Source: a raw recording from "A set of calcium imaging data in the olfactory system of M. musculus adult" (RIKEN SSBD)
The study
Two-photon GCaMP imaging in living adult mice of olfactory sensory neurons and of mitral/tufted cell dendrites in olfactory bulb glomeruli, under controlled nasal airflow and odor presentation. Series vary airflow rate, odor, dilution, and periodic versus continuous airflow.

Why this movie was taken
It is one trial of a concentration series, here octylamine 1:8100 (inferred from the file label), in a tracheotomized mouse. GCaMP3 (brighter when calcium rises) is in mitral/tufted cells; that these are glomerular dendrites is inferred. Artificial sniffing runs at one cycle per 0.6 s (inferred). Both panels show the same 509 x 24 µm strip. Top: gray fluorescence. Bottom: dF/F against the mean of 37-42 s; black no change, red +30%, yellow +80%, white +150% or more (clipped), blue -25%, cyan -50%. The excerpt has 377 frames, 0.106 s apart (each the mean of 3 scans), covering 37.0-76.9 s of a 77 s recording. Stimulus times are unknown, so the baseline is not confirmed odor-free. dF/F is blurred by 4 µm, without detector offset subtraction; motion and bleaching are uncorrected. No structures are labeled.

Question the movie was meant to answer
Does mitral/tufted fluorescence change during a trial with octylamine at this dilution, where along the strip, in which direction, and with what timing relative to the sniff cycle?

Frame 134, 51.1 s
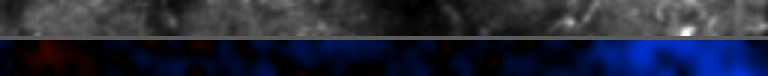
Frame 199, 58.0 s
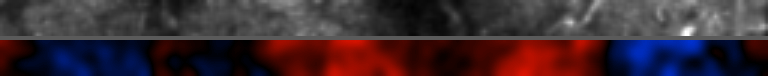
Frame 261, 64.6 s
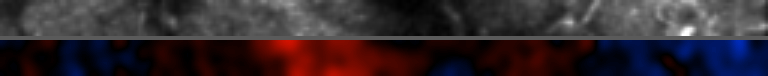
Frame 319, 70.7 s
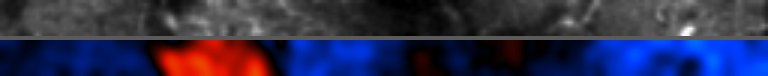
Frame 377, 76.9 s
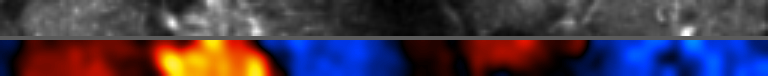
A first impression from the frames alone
One glomerulus is strongly excited just as the sniff rhythm stops in its neighbours. Seen: when the 0.6 s rhythm ends at about 70.1 s, GCaMP3 in this zone leaves about +9%, reaches about +24% by 70.7 s and about +65% by 74.5 s, and stays near +50% at the end. The adjoining inner edge drops to 15-20% below reference at the same time, and the oblique border between them stays sharp. This is the largest signal of the trial, yet the zone barely responded in the 55-62 s episode. Inference: the tufts are normally held down by airflow-driven neighbours or by the sniff itself and are freed when it stops, or steady flow or residual odor excites them. Mitral/tufted tufts with an 'airflow-off' response would be unusual, because sensory neurons are generally thought to be excited by airflow.

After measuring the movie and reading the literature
Some brain inputs brighten when the sniff rhythm stops
In one recording of a mouse's smell-processing brain area, when the artificial sniffing rhythm disappeared, three neighbouring regions dimmed, while one zone that had hardly reacted to an earlier odor-like episode brightened strongly within about a second and stayed bright; why is not known.

The bulb is driven by nasal airflow as well as odor. In this trial three neuropil regions pulse at 1.67 Hz. An odor-like episode from about 55.2 s strongly excites the inner edge but barely the zone beside the gap. At about 70.1 s the pulsing ends in those regions, and all three fall below their earlier troughs. That nasal airflow stopped is inferred; there is no flow log.

What is seen, once in one movie: the zone rises from about +7% to +24% by 70.6-70.9 s, +67% at 74.4 s, and is still +53% at 76-77 s. Its step is about seven times any other before 69 s outside the odor onset. At 70.6-71.3 s it is the only sizeable rising block, 14% of columns, while 67% fall. The gap process follows it (r 0.93), the same filaments brighten in place, and the border is a consistent oblique line.

Could processing make this? Averaging three scans and 4 µm blur can soften borders and hide order below 0.1 s, but not create a sustained rise. The detector offset and gamma change amplitude, not sign. The reference (37-42 s) is itself rhythmic, so 'blue' means below a driven state. A strip hides depth: an axial shift is unlikely but unmeasured. The excerpt omits 0-37 s, which may contain other stops.

Evidence against the first reader's mechanism: before the stop the zone moves with, not against, its neighbours (slow r 0.39 to 0.63 in 37-55 s, 0.48 to 0.84 in 55-62 s; fast r about 0.6-0.7 with the inner edge). It rises slowly (1.47 s), had been creeping up for 8 s, and is joined later by left and dim regions. A possible residual rhythm in the zone is unresolved. Negative slow correlations just before the stop (-0.93, -0.97) are drifts and carry little weight.

I therefore claim only excitation coincident with the end of the rhythm. Some effect of airflow ending is the leading account (about 40%), then a new stimulus or steady flow (30%), late odor (15%), spontaneous (8%), axial shift (7%).

Nearest opened paper: in rats, nasal flow mostly switches silent mitral cells on (PMC3027679). Odor-offset rises are known in about 2% of responding glomerular regions (PMC3578271). I found no report of mitral/tufted dendrites excited when airflow ends, but Iwata 2017 and Wu 2017 could not be read. The decisive test is aligning all trials, with and without odor, to the pump log and imaging the sensory axons.

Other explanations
(a) A new sensory stimulus at about 70 s (steady flow, valve, other odor) exciting this zone's sensory axons, about 30%. For: large, sustained, zone-specific; no inhibition needed; the zone moved with its neighbours before. Against: three regions fall below their earlier troughs at the same time, so two changes must coincide, unless steady flow does both. Needs the valve log.

(b) Late odor effect: residual odor in still air, or delayed offset rebound, about 15%. For: ramp of 0.93 points/s after the odor-like episode. Against: little response in that episode; the steep rise is locked to the rhythm stop, and the ramp extrapolates to only about +13%.

(c) Axial shift when pumping ends, about 7%. For: depth untracked; inner-edge and right texture correlations fall to about 0.8. Against: lateral shift at most 0.15 px, zone texture 0.93, same filaments brighten over 4 s, opposite signs meet at a structured border.

(d) Coincident spontaneous or brain-state event, about 8%. For: one trial, delayed rises elsewhere. Against: no comparable step earlier in the excerpt (2.7 against 19.9), and near-coincidence with the stop.

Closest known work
Nearest: PMC3027679 (opened), double-tracheotomized rats, deodorized nasal airflow OFF against ON. 12 of 45 mitral cells were air-sensitive: 7 silent to synchronized, 2 silent to unsynchronized, 3 unsynchronized with a rate change of unstated direction. Same: the rhythm needs nasal flow. Left as new: mitral/tufted dendrites brightening as the rhythm ends, beside dendrites that dim, in one event.

PMC3578271 (opened): odor-OFF calcium rises in 2% of 91 responding glomerular regions and 3% of responding juxtaglomerular cells; rebound in 4 of 7 odor-inhibited cells. Same: offset excitation. Differs: odor rather than airflow offset, bulk dyes.
PMC13116878 (opened): nostril plugging lowers group glomerular activity in awake mice, none silent. Differs: 40-80 min scale; no rise on plugging in the text read. It notes 10-15.8% of glomeruli rise under anesthesia.
PMC7378796 (opened): sniff-locking; no stop response in passages read.
PMC12506969 (opened): airflow and bulbar inhibition; no stop response in passages read.
PMC6367436 (opened): lateral inhibition from about 5% of glomeruli; not an airflow test.
PMC6882960 (opened): rebound in anterior olfactory nucleus, another structure.
PMC11908152 (opened): no match for offset or rebound words.
PMC5719977 (opened): background odors; no offset result found.
PMC6596515 (Wu 2017): not open.

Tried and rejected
Neighbour inhibition before the stop: correlations mostly positive, so simple inhibition by the inner edge is not supported. The same test finds the odor-time opposition of left and dim regions (r -0.51), so it can detect opposition.
Persistent 0.6 s rhythm in the zone after the stop: power near 1.6 Hz (2.9 points), broad, about six cycles, absent from inner edge and right; not claimed, but if real it would speak against a complete loss of the rhythm.
Motion as cause of late flicker: correlation with shift -0.24 and 0.0.
Display scaling: same sign and timing in gray and dF/F; amplitude differs.
Bleaching: right drifts down before, but the change at 70 s is abrupt and the zone rises.
Causal order from onsets: rejected, 1-2 frames and slow GCaMP3.

